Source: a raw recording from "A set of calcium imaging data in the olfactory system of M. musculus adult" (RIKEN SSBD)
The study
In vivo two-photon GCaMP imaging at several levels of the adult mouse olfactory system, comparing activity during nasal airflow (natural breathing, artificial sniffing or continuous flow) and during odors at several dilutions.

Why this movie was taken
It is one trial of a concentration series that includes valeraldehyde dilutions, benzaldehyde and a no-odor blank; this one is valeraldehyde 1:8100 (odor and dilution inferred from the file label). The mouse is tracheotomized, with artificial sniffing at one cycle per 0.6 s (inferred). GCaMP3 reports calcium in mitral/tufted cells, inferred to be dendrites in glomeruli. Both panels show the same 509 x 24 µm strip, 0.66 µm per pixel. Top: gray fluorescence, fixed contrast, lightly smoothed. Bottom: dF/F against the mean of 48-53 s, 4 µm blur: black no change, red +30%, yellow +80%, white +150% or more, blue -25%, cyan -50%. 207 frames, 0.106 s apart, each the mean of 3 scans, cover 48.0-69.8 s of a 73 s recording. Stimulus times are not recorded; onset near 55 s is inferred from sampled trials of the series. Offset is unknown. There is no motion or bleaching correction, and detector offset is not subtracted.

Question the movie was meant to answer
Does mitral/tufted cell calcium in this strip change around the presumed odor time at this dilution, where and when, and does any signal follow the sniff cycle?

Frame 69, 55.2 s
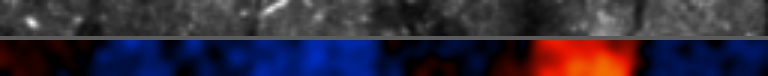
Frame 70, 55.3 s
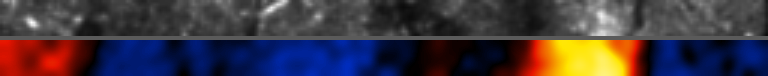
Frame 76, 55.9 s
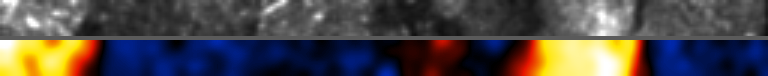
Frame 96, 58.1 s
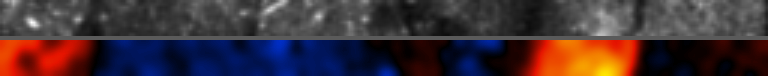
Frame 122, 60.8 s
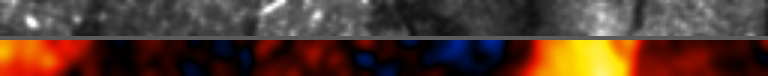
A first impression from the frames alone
Odor advances one glomerulus within the sniff while another keeps its phase. From the notes: its lead over the centre grows from about 0.04-0.05 s before odor to about 0.14 s during odor. The same shift appears at 1:2700 and not without odor. Frames agree: both recruited glomeruli had turned down from their 60.7 s peak while the centre was still reaching its own at 60.8 s. Inference: chemical drive and airflow drive reach these dendrites at different sniff phases, or stronger drive crosses threshold sooner. Relative timing between glomeruli could therefore carry odor information on top of an airflow clock.

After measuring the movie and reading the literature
Odor moves one glomerulus earlier in the sniff
In two of two weak-odor recordings from one mouse, one strongly activated spot in the smell-processing brain region began to peak about 0.09 seconds earlier in each artificial sniff while a reference spot kept its timing, although the calcium sensor itself may account for part of the shift.

Three tests could not be run on these files: unaveraged scans, a recorded sniff, and sensory-axon imaging. The cause of the shift is therefore inferred.

What is seen is firm for one glomerulus in one mouse. Before odor it pulses with the artificial sniff, peaking about 45 ms before the centre. With dilute valeraldehyde it brightens strongly and leads by 132 ms, while the centre holds its timing to 3 ms. The advance appears in 2 of 2 low-dose trials, 87 ms (72-103) and 93 ms (81-105), and in 0 of 1 blank (-2 ms, -18 to 15). It survives 96 analysis choices, separate odd and even frames, and timing by single peaks. Synthetic traces averaged and sampled as this movie was return injected shifts correctly, with a largest false shift of 28 ms, so the three-scan averaging did not make it.

Other regions do not all hold still. L2 is delayed by 18 and 36 ms in the two trials; the middle region by 69 ms in one but not the other. The advance therefore ranges from 54 to 156 ms with the reference chosen, though it is always an advance. After odor at 1:2700 the lead has not returned to baseline (87 against 47 ms).

The simplest reading is that odor adds a drive peaking earlier in the sniff than the no-odor rhythm. The main rival is the calcium sensor. Simulated sensors matched to these amplitudes shift earlier from size alone, typically by 24-44 ms; 2 of 88 matched settings in the wider run reach 72 ms, the lower bound at 1:8100, and none reaches 87. So the sensor may supply a third or more of the shift and, with constants I did not try, conceivably all. The left glomerulus's smaller advance is no independent support, since the sensor alone could give it; and its stillness in the blank is no refutation, since almost no shift is expected there.

The idea that stronger odor crosses threshold sooner gets no support: a threefold dose change left the shift nearly unaltered, though saturation could hide it. The two 1:100 trials cannot test the claim, since the centre is recruited and the clock is uncertain.

This is unlikely to be new. By inference the recordings belong to Iwata, Kiyonari and Imai 2017, which I could not open. The nearest paper I opened summarises it as showing odor-induced phase shifts of airflow-driven mitral/tufted oscillations. Latency advances with concentration are also established for mitral cells. What remains is the size of the shift in one glomerulus, with a caution about the sensor.

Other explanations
1. Indicator nonlinearity with no neural shift: about 20% as sole cause, likely as partial cause. For: simulated calcium sensors matched to the strong glomerulus advance with size alone: median 28 ms, maximum 75 in 198 matched settings; median 24-44 by drive shape, maximum 82, in 88 matched settings over wider ranges. Only 2 of these 88 reach 72 ms, the lower bound at 1:8100, and 0 reach 87. The left glomerulus's +18 and +39 ms is within what the sensor alone gives (matched median 9, maximum 40), so it is no second example. Against: observed 87 and 93 ms exceed every matched setting. Weak controls: the blank's left glomerulus does not shift (+1 [-20,19] ms) when its modulation triples, but the model predicts only about 4 ms there, so this cannot decide; the lack of relation to local dF/F is also weak because baseline includes detector offset. Ranges were my choice, not measured GCaMP3 constants.
2. Inhibition reshaping responses: about 5% as main cause here; it fits the delay and smaller amplitude of L2.
3. Pre-odor rhythm partly borrowed as out-of-focus glow: about 8%. The uniform pre-odor lead does not exclude it; no out-of-focus measurement is possible in this strip.
4. Frame averaging, aliasing, trend or clipping: about 1%. Synthetic traces sampled and 3-scan averaged this way with fourfold larger odor pulses and a decaying trend return injected shifts of 0, 30, 60, 90 ms as 0.5, 29, 59, 90 (SD 9-11; largest false shift 28 ms in 200).
5. Motion or a sniff-clock change: about 1%. The centre's clock holds in the same frames; no registration was run.

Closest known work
Nearest that I opened: PMC12506969 (passages), which describes Iwata et al. 2017 (no PMC id, not opened): odor-induced phase shift on an airflow rhythm in mitral/tufted cells, probably from these data. What is left as new: only the numbers for this glomerulus.
PMC6306510 (passages opened): same direction; higher concentration advances early mitral-cell excitation, while tufted cells are reported to stay put. Differs: awake whole-cell recording, concentration steps rather than air versus odor.
PMC4672005 (passages opened): mitral/tufted spike latency versus concentration; no glomerular airflow reference.
PMC8059884 (passages opened): glutamate imaging, latencies differ between glomeruli and odors; no within-glomerulus air-to-odor shift in the passages read.
PMC7378796 (passages opened): sniff-locked GCaMP6f with 75-100 ms calcium lag behind spikes; bears on the indicator rival.
PMC6597857 (passages opened): artificial-inhalation latencies by cell type.
PMC6325545 (passages opened): latency varies with sniff duration.

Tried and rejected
Absolute phase on an extrapolated sniff clock for the 1:100 trials: a 1 ms period error moves late phases by 10-30 ms, and at valeraldehyde 1:100 responses are large and transient, so the 275 ms apparent advance is not interpreted. In benzaldehyde 1:100 the strong-centre lead starts at about 110 ms, falls to 15 and climbs to 166 during odor, and does not fit a simple fixed advance. After both 1:100 odors the strong glomerulus oscillates near half a cycle from its pre-odor phase; without a sniff trace this could be a clock change and is left open. The left glomerulus as a second case: rejected, since the simulated sensor alone can give its shift. The blank's left glomerulus as proof against the indicator: withdrawn, since the model predicts almost no shift at that size. First simulation failed numerically; redone. The right region has too little modulation to phase.

